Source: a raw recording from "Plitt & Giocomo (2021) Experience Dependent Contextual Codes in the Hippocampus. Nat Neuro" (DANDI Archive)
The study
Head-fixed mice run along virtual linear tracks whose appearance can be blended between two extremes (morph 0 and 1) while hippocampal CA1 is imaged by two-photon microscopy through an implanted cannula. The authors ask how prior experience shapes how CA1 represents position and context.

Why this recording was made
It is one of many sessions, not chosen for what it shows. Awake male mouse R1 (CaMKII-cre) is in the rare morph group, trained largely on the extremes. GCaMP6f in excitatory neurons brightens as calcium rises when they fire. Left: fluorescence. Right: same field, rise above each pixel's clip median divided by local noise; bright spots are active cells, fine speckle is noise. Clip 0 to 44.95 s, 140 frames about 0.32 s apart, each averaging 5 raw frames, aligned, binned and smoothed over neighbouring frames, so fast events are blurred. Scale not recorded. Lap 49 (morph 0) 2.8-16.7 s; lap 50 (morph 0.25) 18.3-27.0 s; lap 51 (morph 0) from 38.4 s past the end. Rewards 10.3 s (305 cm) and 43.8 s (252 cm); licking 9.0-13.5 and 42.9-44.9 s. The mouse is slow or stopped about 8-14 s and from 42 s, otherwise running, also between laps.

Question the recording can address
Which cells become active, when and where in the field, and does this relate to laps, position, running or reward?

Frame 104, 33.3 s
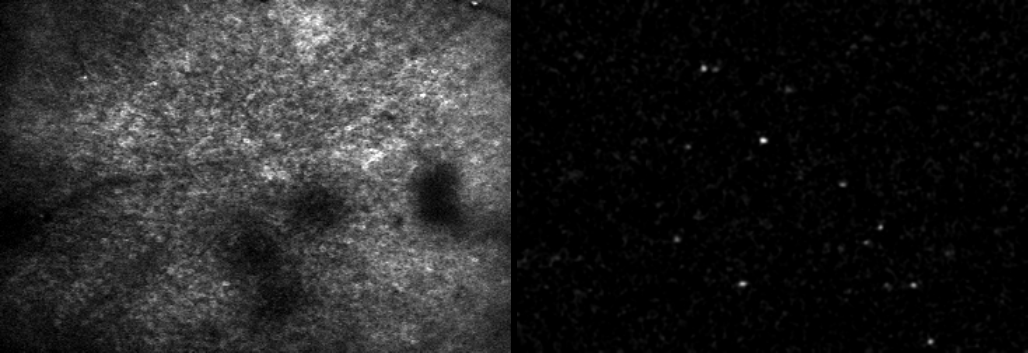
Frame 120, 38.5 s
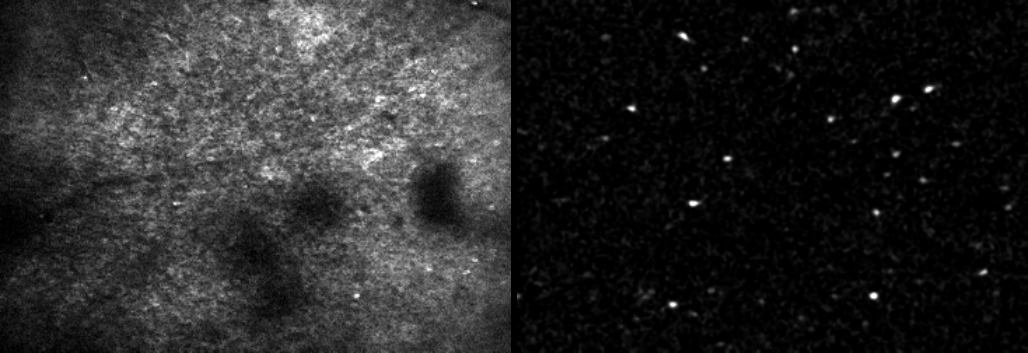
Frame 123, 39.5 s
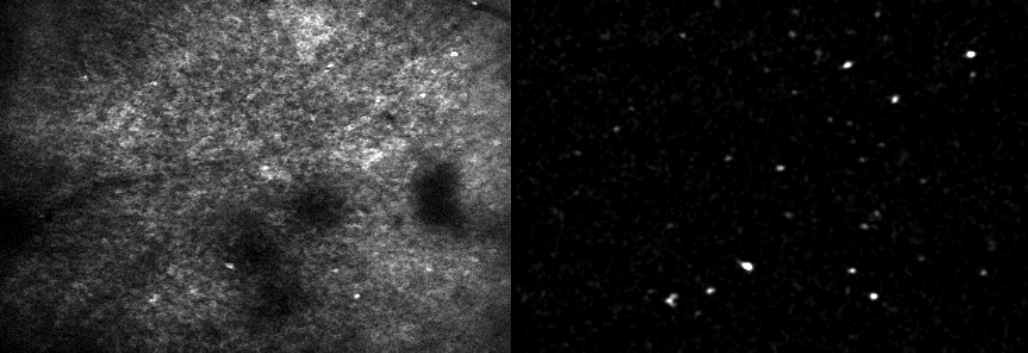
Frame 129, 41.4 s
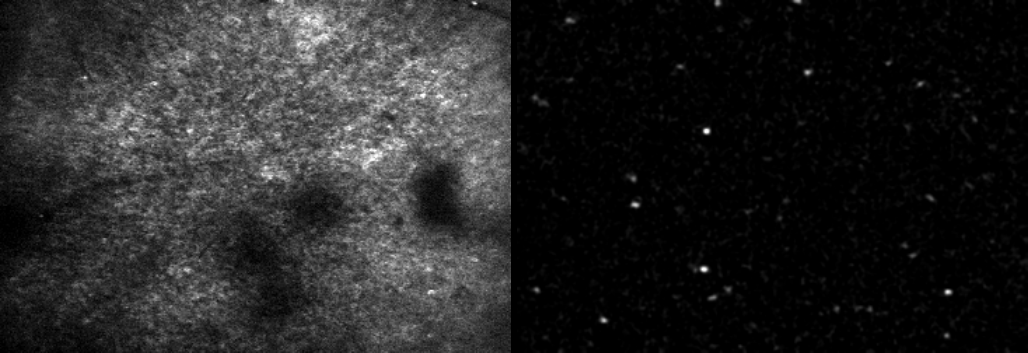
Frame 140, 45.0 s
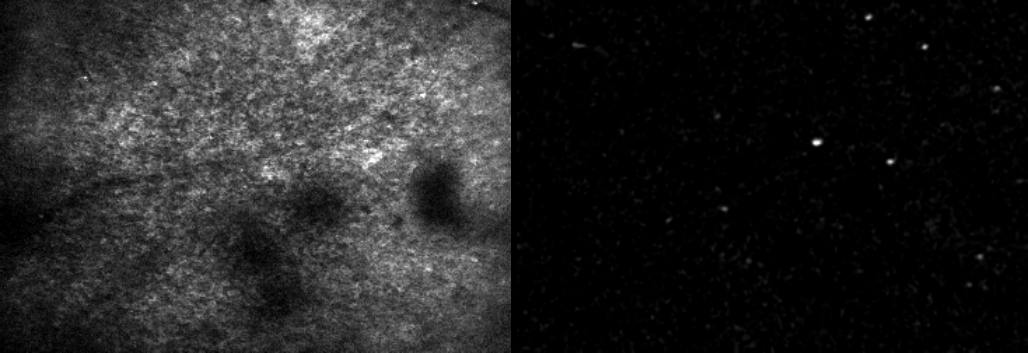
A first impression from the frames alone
A previously silent cell produces a large, prolonged event at a place already traversed: a candidate plateau event creating a new field. The cell rises at 42.0 s, is bright in raw fluorescence from 42.4 to 44.0 s and is nearly gone by 45.0 s, although it was silent at this place in lap 49. It starts before licking (42.9 s) and reward (43.8 s) and fades while licking continues, so consumption does not explain it. In other work, one large dendritic plateau can make a silent CA1 cell into a place cell (behavioural timescale plasticity). A first, strong and long event is what that would look like, but the clip ends before the test (inference).

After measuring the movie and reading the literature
Large lone cell event near a reward stop
One hippocampal cell that had been quiet for 42 seconds lit up strongly for about two seconds as the mouse slowed before a reward, but most cells active at that stop were likewise quiet at the same place before, and the clip ends too soon to show whether a new place field was made.

Whether this event created a new place field cannot be tested: the clip has no later lap. A test of my own first explanation, a general reward-approach or stop response, came out against it.

What is seen is one cell, once. A cell-sized spot left of the middle dark patch is at noise for 42 s, rises at 42.0 s and is nearly gone at 45 s. It has the largest rise of 360 sites. It was silent on both earlier passes of the place and at the lap-49 stop, licking and reward. Alignment, field brightness and spot size rule against motion or focus.

Processing matters for its shape, not its existence. Display clipping flattens the top; unclipped pixels show a rounded peak at 43.3 s and a 1.7 s width. Simulated averaging and smoothing turn a brief burst into 0.7-1.3 s, so they do not account for all of the width. The excerpt does limit the word "silent": it covers 42 s, and cells with fields visited rarely would look silent too.

The cell is not alone. In lap 51, 15 of 19 sites peaking after the mouse slowed had not fired within 40 cm on lap 49, against 14 of 37 during running (p 0.005; 0.0002-0.005 across 12 variants). Yet these are not reward cells in general: of 18 sites active before the lap-51 reward, 0 were active before the lap-49 reward, and 4 of 117 over four movies, about chance. Nor are one-off events concentrated at the stop; they are more frequent at the end of lap 49 and in lap 50. I therefore prefer strong, one-off or lap-variable firing, perhaps conditional on slowing here (about 60%). Against an ordinary event stand its rank and its length: only 6 of 49 slow-period events in this movie last as long. The 28 cm took 2 s against 0.77 s on lap 49, so dwell is still a confound, and listed position and speed disagree just before onset.

The same tissue in another movie of the mouse shows the cell silent, but 0 of 20 place-locked sites recurred in its lap 46 and 3 of 20 in lap 47, so this says little.

The source paper could not be opened. PMC12483510 already reports large single transients that start fields and larger ones that do not, with the laps this clip lacks. Nothing new is left beyond one example without follow-up. Field induction: about 8%. The cell's trace through the remaining recording would decide.

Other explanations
1) Induction leaving a new field: about 8%. For: earlier silence, largest rise, long firing. Against: no later lap; published plateau-like events often leave no field (about 8% success in an odour task; larger solitary transients without fields). 
2) Plateau-like burst leaving no field: about 10%. Somatic calcium here cannot separate it from ordinary bursting. 
3) Existing but unreliable field near 225-250 cm, missed on laps 49 and 50: about 15%. For: 14 of 37 running-zone sites also missed lap 49. Against: silent on 2 of 2 passes. 
4) General reward-approach or stop cell: about 6%. Against: silent at the lap-49 stop. Of 18 sites active (z>10) in the 2 s before reward in lap 51, 0 were active before the lap-49 reward; over 4 movies 4 of 117, about what control windows give (summed means 3.0); 1 of 19 stop sites was active at the lap-49 stop. Two rewards per movie, often on different morphs. 
5) Motion, focus or display artefact: about 1%.

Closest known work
Nearest: PMC12483510 (passages read): two-photon CA1 in head-fixed mice in VR. New fields appear in familiar tracks after one large transient, and larger solitary transients often leave none. Same: one large event in a cell inactive there before. Differs: it has laps before and after. Nothing is left as new here except one more example without follow-up. 
PMC13247236 (passages read): plateau-like CA1 events in an odour task, about 8% followed by a field; non-spatial. 
PMC13400744 (passages read): CA1 place cells encode location in immobility; juxtacellular stimulation then can induce fields. 
PMC12229899 (passages read): reward-relative CA1 cells; slowing is an acknowledged confound in linear VR. My reward-aligned test did not find this pattern, with only two rewards per movie. 
PMC12229891 (passages read): goal- and space-referenced place cells; plateaus recorded intracellularly. 
PMC8776257 (abstract opening only): BTSP reshapes existing fields.

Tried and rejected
General reward or stop cell: tested and not supported. Single brief burst stretched by processing: simulated 5-frame averaging plus 1-2-1 smoothing gives FWHM 0.7-1.2 s for bursts up to 0.3 s with decay constants 0.2-0.7 s, and 1.34 s even at 1.0 s, against 1.7 s observed; firing was probably sustained for over 1 s (inference). Slowing as full explanation of duration: only partly supported; slow-period events have longer medians in 4 of 5 movies (this one 1.29 v 0.97 s; one with only 7 slow events), equal in rec_15970427. Flat top: display clipping. Silence in rec_15970427: kept as weak only. The registration run in a check failed with an error and was redone in a check. Listed lap-51 position and speed disagree for 40-42 s (121 cm in 2 s against a mean of 37 cm/s), so position at onset is uncertain.

